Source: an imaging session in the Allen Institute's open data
# A motor cortex neuron that earned water and was silenced by drinking it

For 23 minutes, one neuron in a mouse's motor cortex controlled the animal's water. When the cell fired, a spout moved towards the mouth. It brought the spout home on 60 of 70 trials, which looks like mastery. Yet the neuron showed no detectable response to the signal that started each trial. It was a busy cell that burst every few seconds anyway, and the event it followed most reliably was the drink, which cut its bursting short.

Midway through the session the neuron became more active for about eight minutes. The extra bursts came between trials, where they held up the next one, and the mouse ended up earning water more slowly. The neuron also belonged to a small group of cells that had been rising and falling together, in opposition to a second group, before the task began. Its companions shared its silence during drinking, but not the timing of its rise.

## The circuit and the task

The cells lay about 125 micrometres below the surface of primary motor cortex, in the upper part of layer 2/3. Excitatory neurons in this layer combine input from sensory cortex and thalamus, excite one another, and drive the deeper cells that send commands out of the cortex. In this four-month-old female mouse they made GCaMP6s, a protein that brightens when a cell fires and fades over a second or two. A two-photon microscope followed 25 hand-picked cells about 19 times a second, through five minutes without a task and then through the task. Below, "activity" means firing estimated from that brightness, with the slow fade discounted.

One cell, the conditioned neuron, drove the spout. After a start cue it had ten seconds to move the spout six millimetres, and the further its brightness rose above a threshold, the faster the spout came. A lick at the arrived spout released water. A programmed pause followed, and then came a rule that matters here: the next trial could not start until the neuron had stayed below threshold for half a second.

The experimenter adjusted the threshold during the first four trials. The "first half" and "second half" below are the remaining 66 trials, 33 each, under a fixed threshold. They lasted 7 and 13 minutes.

Other work sets the expectation. In a study of this task across ten mice, conditioned neurons became more active within tens of trials, more so than their neighbours, while trials shortened and rewards came faster (Daie and colleagues, 2026, bioRxiv preprint). Those neurons were chosen for being active but only weakly responsive to the cue, so this one may have started that way by design.

## The neuron won trials without following the cue

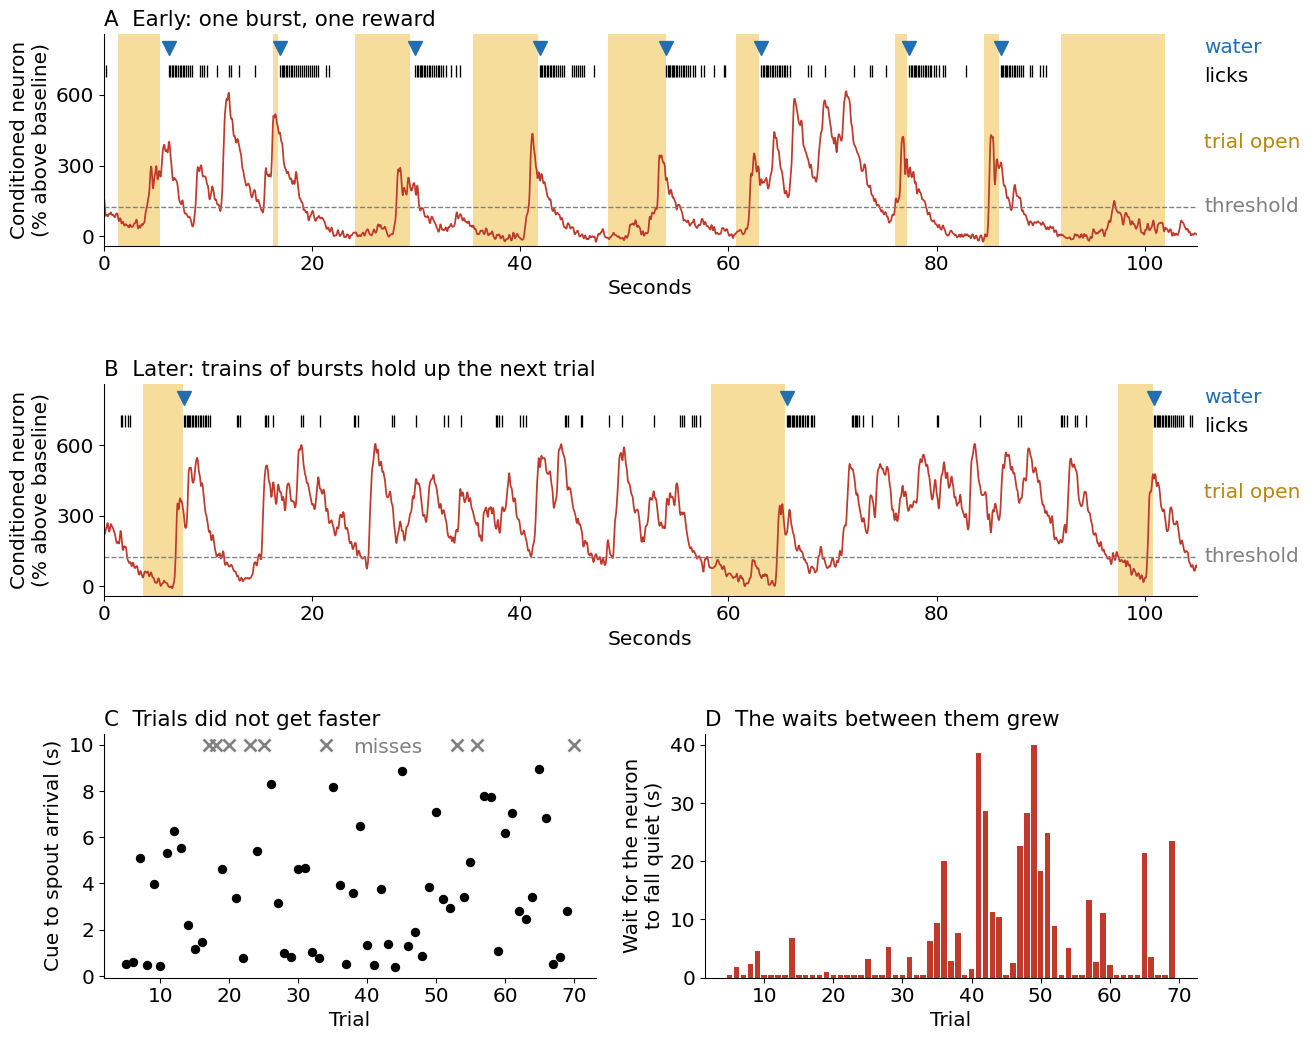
A typical burst took the conditioned neuron to about six times its resting brightness, and one burst was usually enough (panel A). On successful trials the spout made 84% of its steps in the last second before arriving. A trial was mostly a wait for the next burst. But the cue came 0.8 seconds after the required quiet spell, and on 20 of 66 trials the neuron was already back above threshold.

The cue did not detectably shorten the wait. Starting from quiet, the neuron burst at a rate of about 8 per minute in the first second after the cue and 9 per minute in the rest of the trial, although the first figure rests on a handful of bursts. The cue, or the withdrawal of the spout that accompanied it, did reach this patch of cortex, exciting three other cells and suppressing two or three.

Under the fixed threshold the neuron succeeded on 86% of trials. The same activity, slid in time so that it bore no relation to the cues, would have succeeded on 88% (80 to 94% across different shifts). Trials did not speed up either (panel C). The median time to bring in the spout, counting misses as ten seconds, was 4.0 seconds in the first half and 3.4 in the second (p = 0.9). Successes went from 27 to 30 out of 33.

Being in the task may still have helped. The neuron's activity from before the task would have won only 12 of 19 simulated trials, with four of the seven failures falling in one long silence. Perhaps an engaged mouse kept this cell in a bursting state, and the ten-second window was generous enough to catch a burst nearly every time.

## More firing brought less water

The conditioned neuron was above threshold for 41% of the time before the task, 42% in the first half and 64% in the second. While a trial was open, its burst rate hardly changed, from 7.5 to 8.3 per minute. Between the end of a drink and the next cue it rose from 8.2 to 12.5 per minute. Bursts now came in trains, each arriving before the last had faded (panel B).

Those trains blocked the next trial. The average wait for the neuron to fall quiet grew from 2.3 to 10.4 seconds (p = 0.002), and the longest lasted 40 seconds (panel D). The reward rate fell from 3.8 to 2.3 per minute, and the waits accounted for about 70% of the added time. Daie and colleagues saw the same side effect in mild form: over the first 40 trials, intervals lengthened by about a second, but reward rates still rose.

The rig probably amplified the problem. Part of its programmed pause lasted about a fifth as long as the whole previous trial. A short pause tested the neuron while it was still subdued from drinking, whereas a long one gave it time to resume bursting, which lengthened that trial and so the next pause. Given the same activity, pauses as short as those of the first half would have cut the second half's average wait from about ten seconds to seven. That leaves most of the increase to the neuron.

One reading is that reward strengthened the tendency to burst without teaching the cell when to do it. Two observations argue for caution. In the four opening trials the neuron had already spent 63% of the time above the eventual threshold, so the second half only restored the level at which the task began. And the increase did not hold: in the last five minutes it was above threshold only 50% of the time. A passing change in the animal's state fits as well as learning does.

## Drinking suppressed four of the busiest cells

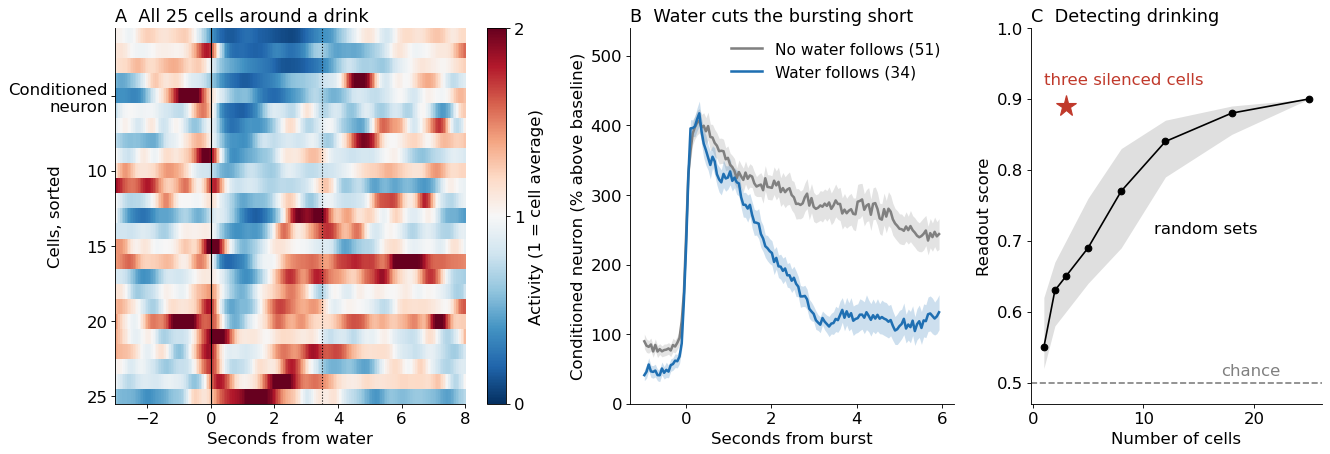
Each reward set off a bout of about 20 licks lasting 3.5 seconds (its end is the dotted line in panel A). Between half a second and three seconds into the drink, nine of the 25 cells were reliably less active than usual and only two were more active. Four of the six busiest cells were hit hard. The conditioned neuron lost 60% of its average activity, and three others lost 72%, 75% and 84%. Each of the four fell below its average on more than 50 of the 60 drinks. Taken together, those three others recovered about 4.2 seconds after the water arrived, some 0.7 seconds after the last lick.

The conditioned neuron had usually just fired when water came, so it might simply have been spent. But bursts of similar size that brought no water were followed by nearly three times as much activity over the next few seconds (panel B). On nine trials the mouse left the arrived spout untouched for two to twelve seconds. The conditioned neuron and two of the others kept firing at about 120% of their averages during that delay, and each dropped below a quarter once drinking began (p = 0.004). For them, the spout's arrival does not explain the silence. The fourth cell was already quiet during the delay.

The brain did shift during drinking, by an estimated micrometre in depth. However, the suppression was about as deep on the 21 drinks with little shift, and six nearly silent cells kept their brightness, so the image as a whole did not dim.

This silence gave a clear report of behaviour (panel C). On a scale where 0.5 is guessing and 1 is perfect, the 25 cells together distinguished drinking from other moments with a score of 0.90, in stretches of the session held back for testing. A typical single cell scored 0.55, eight random cells 0.77 and twelve 0.84. Three strongly silenced cells, picked with hindsight, scored 0.89 by themselves. Brain motion alone scored 0.70.

In the mouth region of premotor cortex, only 15% of lick-responsive putative pyramidal cells are suppressed (Giordano and colleagues, 2023, Journal of Neuroscience). Here too excitation prevailed at the first lick, and suppression dominated only as drinking went on. A reasonable guess is that the busy cells serve some other action, perhaps of the forelimb or trunk, that stops when the mouse drinks. Local inhibition could also contribute, since inhibitory neurons in primary motor cortex are known to respond to reward (Lee and colleagues, 2022, eLife).

## Some cells paused for any lick, and others told dry from wet

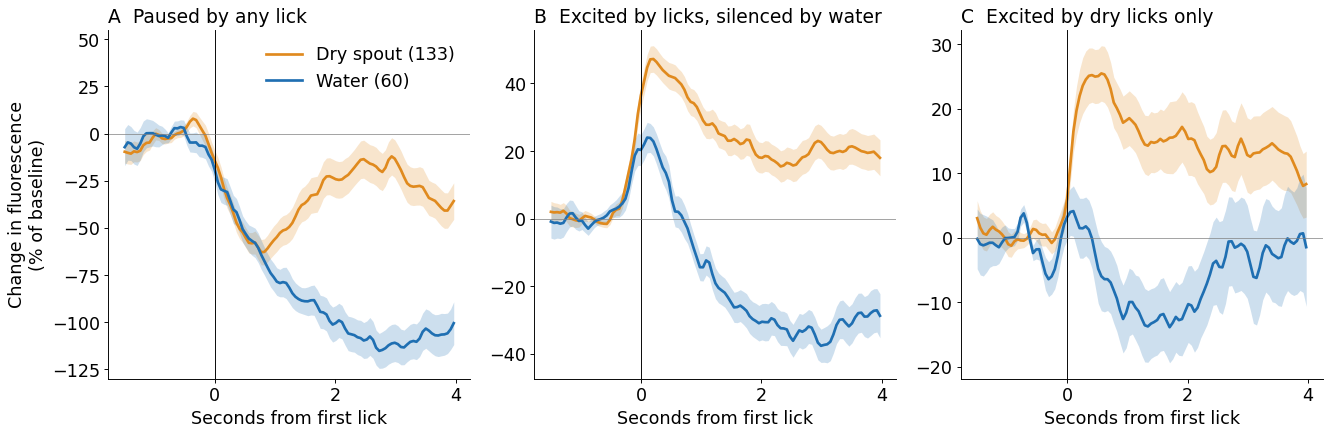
After a reward the spout stayed within reach, and the mouse kept checking it, typically with two licks every four or five seconds. These 133 dry bouts help to separate the act of licking from its result. They briefly suppressed three cells, including the conditioned neuron, and excited ten. Three of those ten were nearly silent cells whose small signals may have come from surrounding fibres. During the 15 dry bouts of five or more licks, the conditioned neuron fell from 181% of its average activity to 73%, so licking itself probably accounts for much of its silence during a drink.

The cells silenced by drinking were not alike. One paused for any lick (panel A). Its brightness fell by the same amount in the first second whether or not water came, and the fall began just before the tongue touched. It recovered quickly after a short dry bout and stayed down through a drink. Another did the opposite at first (panel B). It began firing about 0.2 seconds before contact, on dry and wet licks alike, then stayed active through long dry bouts but fell silent in a drink. Changes that precede contact cannot be caused by the tongue touching or tasting, and probably reflect the command to move or the movement itself.

A third cell responded when the spout was dry (panel C). It gave a clear response, a rise of at least 30% of baseline, on 34 of 133 dry bouts and on 1 of 60 rewarded ones. At random moments such a rise occurred about 10% of the time. The preference held in both halves of the session, and a single dry lick was enough.

Layer 2/3 of motor cortex is known to contain cells that report failed reaches (Levy and colleagues, 2020, Neuron), and this cell could be reporting a failed lick. But its activity peaked only about 0.1 seconds after contact, which leaves little time to notice that water is missing. It may instead distinguish a tentative probe from a lick that expects water.

## Two opposed groups were there before the task

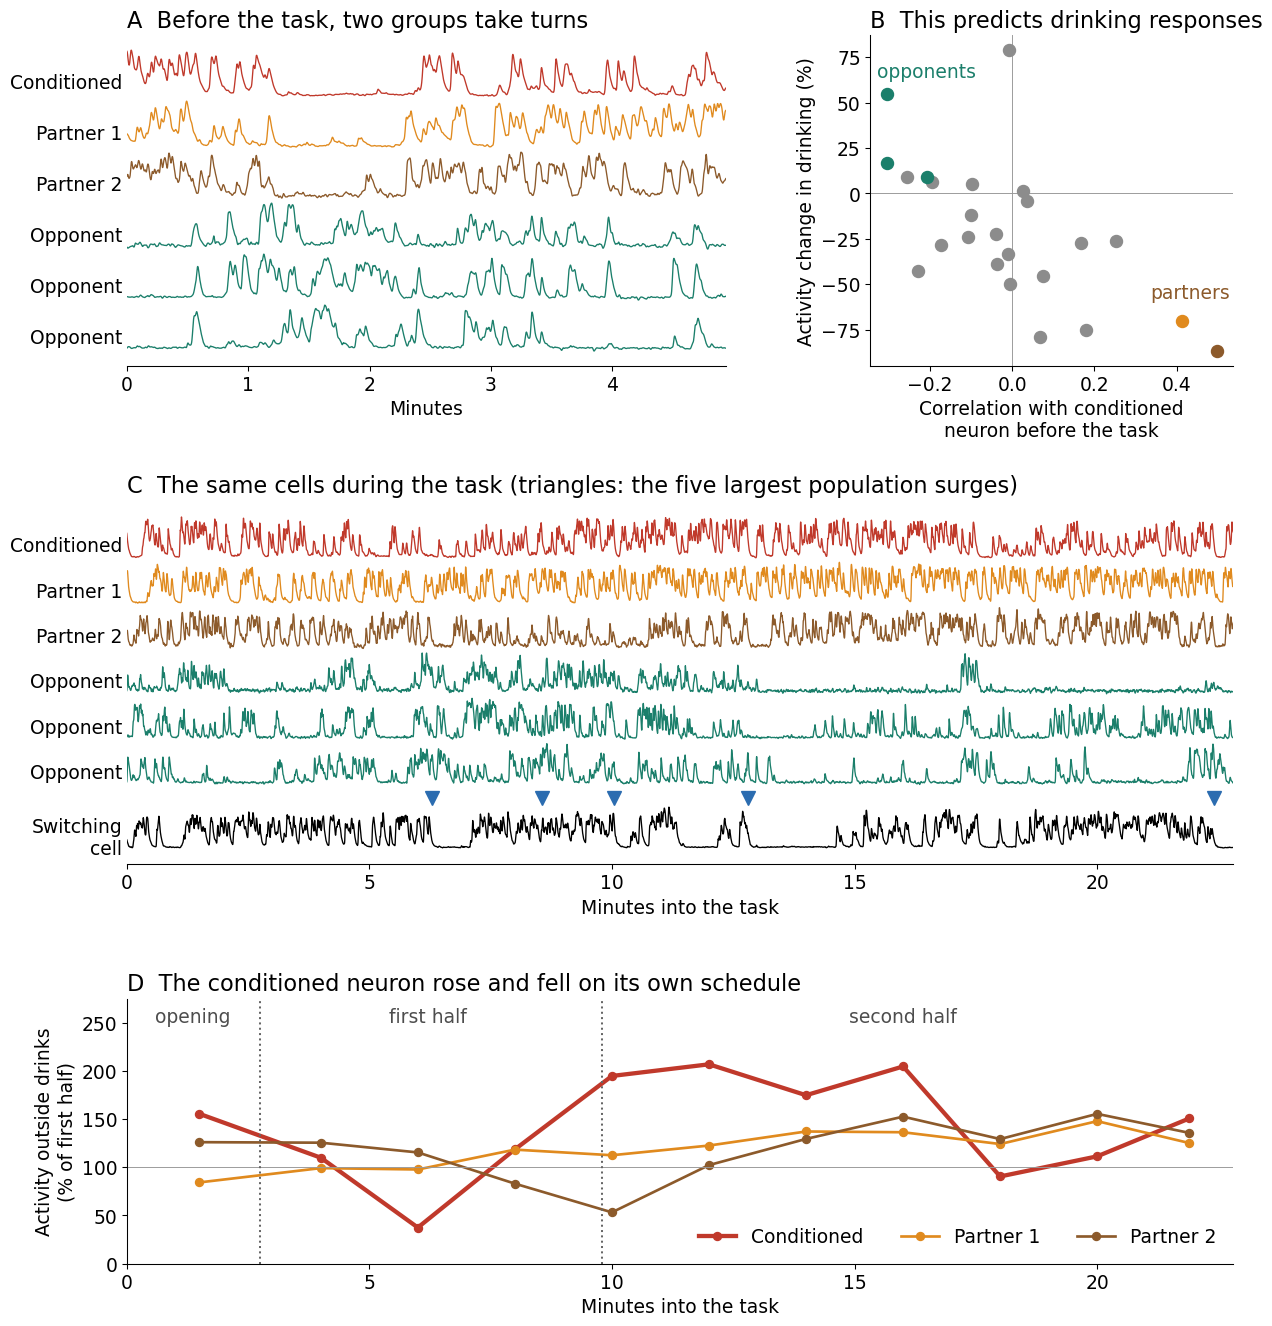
Before any reward had been given that session, the conditioned neuron already had two partners, whose activity correlated with its own at 0.40 and 0.51. Both were among the busy cells that drinking would later silence. Three other cells, its opponents, tended to fire when this trio was quiet (panel A). At one point the trio fell almost silent for about a minute while the opponents fired repeatedly. The two groups correlated at −0.58. That figure is flattered by having chosen the groups from the same five minutes. In the task the opposition was weaker, at −0.22, and it was absent in the first half.

These early relationships forecast what cells would do in the task. The more closely a cell had followed the conditioned neuron beforehand, the more drinking suppressed it (rank correlation −0.59 across 24 cells, p = 0.002; panel B). All three opponents were excited by dry licks, and all three rose 51 to 77% above their average late in the drink, while the trio was still down. Across all 300 pairs of cells, the pattern of correlations before the task resembled that during it (correlation 0.55).

The partners shared active periods more than individual bursts. Over seconds they correlated with the conditioned neuron at about 0.3 during the task, but their fast fluctuations matched at only 0.05 and 0.16, so they were not one cell seen several times. All 24 other cells together predicted at most 10% of the conditioned neuron's moment-to-moment variation. This suggests a shared slow input that permits firing, with the timing of each burst set by inputs particular to the cell. The two groups could inhibit each other through interneurons, or could simply serve two behaviours that the mouse does not perform at once.

## The conditioned neuron rose on its own schedule

From the first half to the second, the conditioned neuron's average signal above baseline grew by 54%. Its two partners, which had no control over the spout, gained 55% and 42%. But any cell silenced by drinking gains when drinks become rarer, and drinks and the recovery from them filled 29% of the first half against 17% of the second. Outside those periods the conditioned neuron's activity grew by 61%, the most of any cell, and its partners' by 32% and 27%.

The timing differed too (panel D). Between nine and eleven minutes the conditioned neuron reached twice its first-half activity, while one partner barely changed and the other halved. Both partners were up from about 13 minutes, and they stayed up when the conditioned neuron subsided at 17. Minute by minute, their activity outside drinks correlated with its own at only 0.27 and 0.01. Its rise therefore probably came from input that they did not share. That fits the finding of Daie and colleagues that this task changes few neurons, although it does not show that the rise was learned.

The three opponents lost 31 to 64% between the halves (panel C), mostly more than three minutes after the conditioned neuron began to rise. Fifteen of the remaining 19 cells also declined, so this was a broad quietening more than a see-saw between two groups.

Drifting focus is an unlikely cause. The conditioned neuron's resting and peak brightness each changed by about 2%. One opponent stopped firing at 13 minutes, stayed silent for four minutes, and then returned for about 25 seconds with bursts as large as before, so it had remained in view.

## One cell switched off for tens of seconds at a time

Another busy cell behaved like a switch (bottom of panel C). It was active for 70% of the task, but seven times it went silent for 15 to 107 seconds, staying off even across cues and rewards, and between silences it fired at full strength.

Four of the five largest surges in the quieter cells were followed by one of these silences. At an arbitrary moment when the cell was active, such a silence followed only about 10% of the time. The longest began near the 13-minute mark, just as the opponent group dropped out, and it spanned the two trials on which the mouse took almost twelve seconds to collect its water.

This pattern was noticed after the fact and rests on five events. Within seconds of those four surges, but not the fifth, the brain jolted sideways by about 1.5 to 3 micrometres. A guess is that they marked large body movements, and that the cell fires for as long as the mouse holds a particular posture.

## What remains open

These results come from one session in one mouse, whose earlier training is not documented here. The cells were chosen by hand, so the fractions describe this sample and probably overstate how busy the layer is. There were no measurements of pupil, limbs, inhibitory cells or cell positions, so arousal, posture, inhibition and distance could not be tested. The programmed pause also contained a slot for blue light, and the records do not show whether any was delivered. The cells gave no clear sign of it, and the silence during drinking began about two seconds before that slot opened, although the opponents' late rise overlaps it.

Within those limits, the session shows that a high success rate need not mean that a neuron is under timed control. This cell's bursts paused for licking and were loosely shared with two partners, but they did not detectably follow the cue.

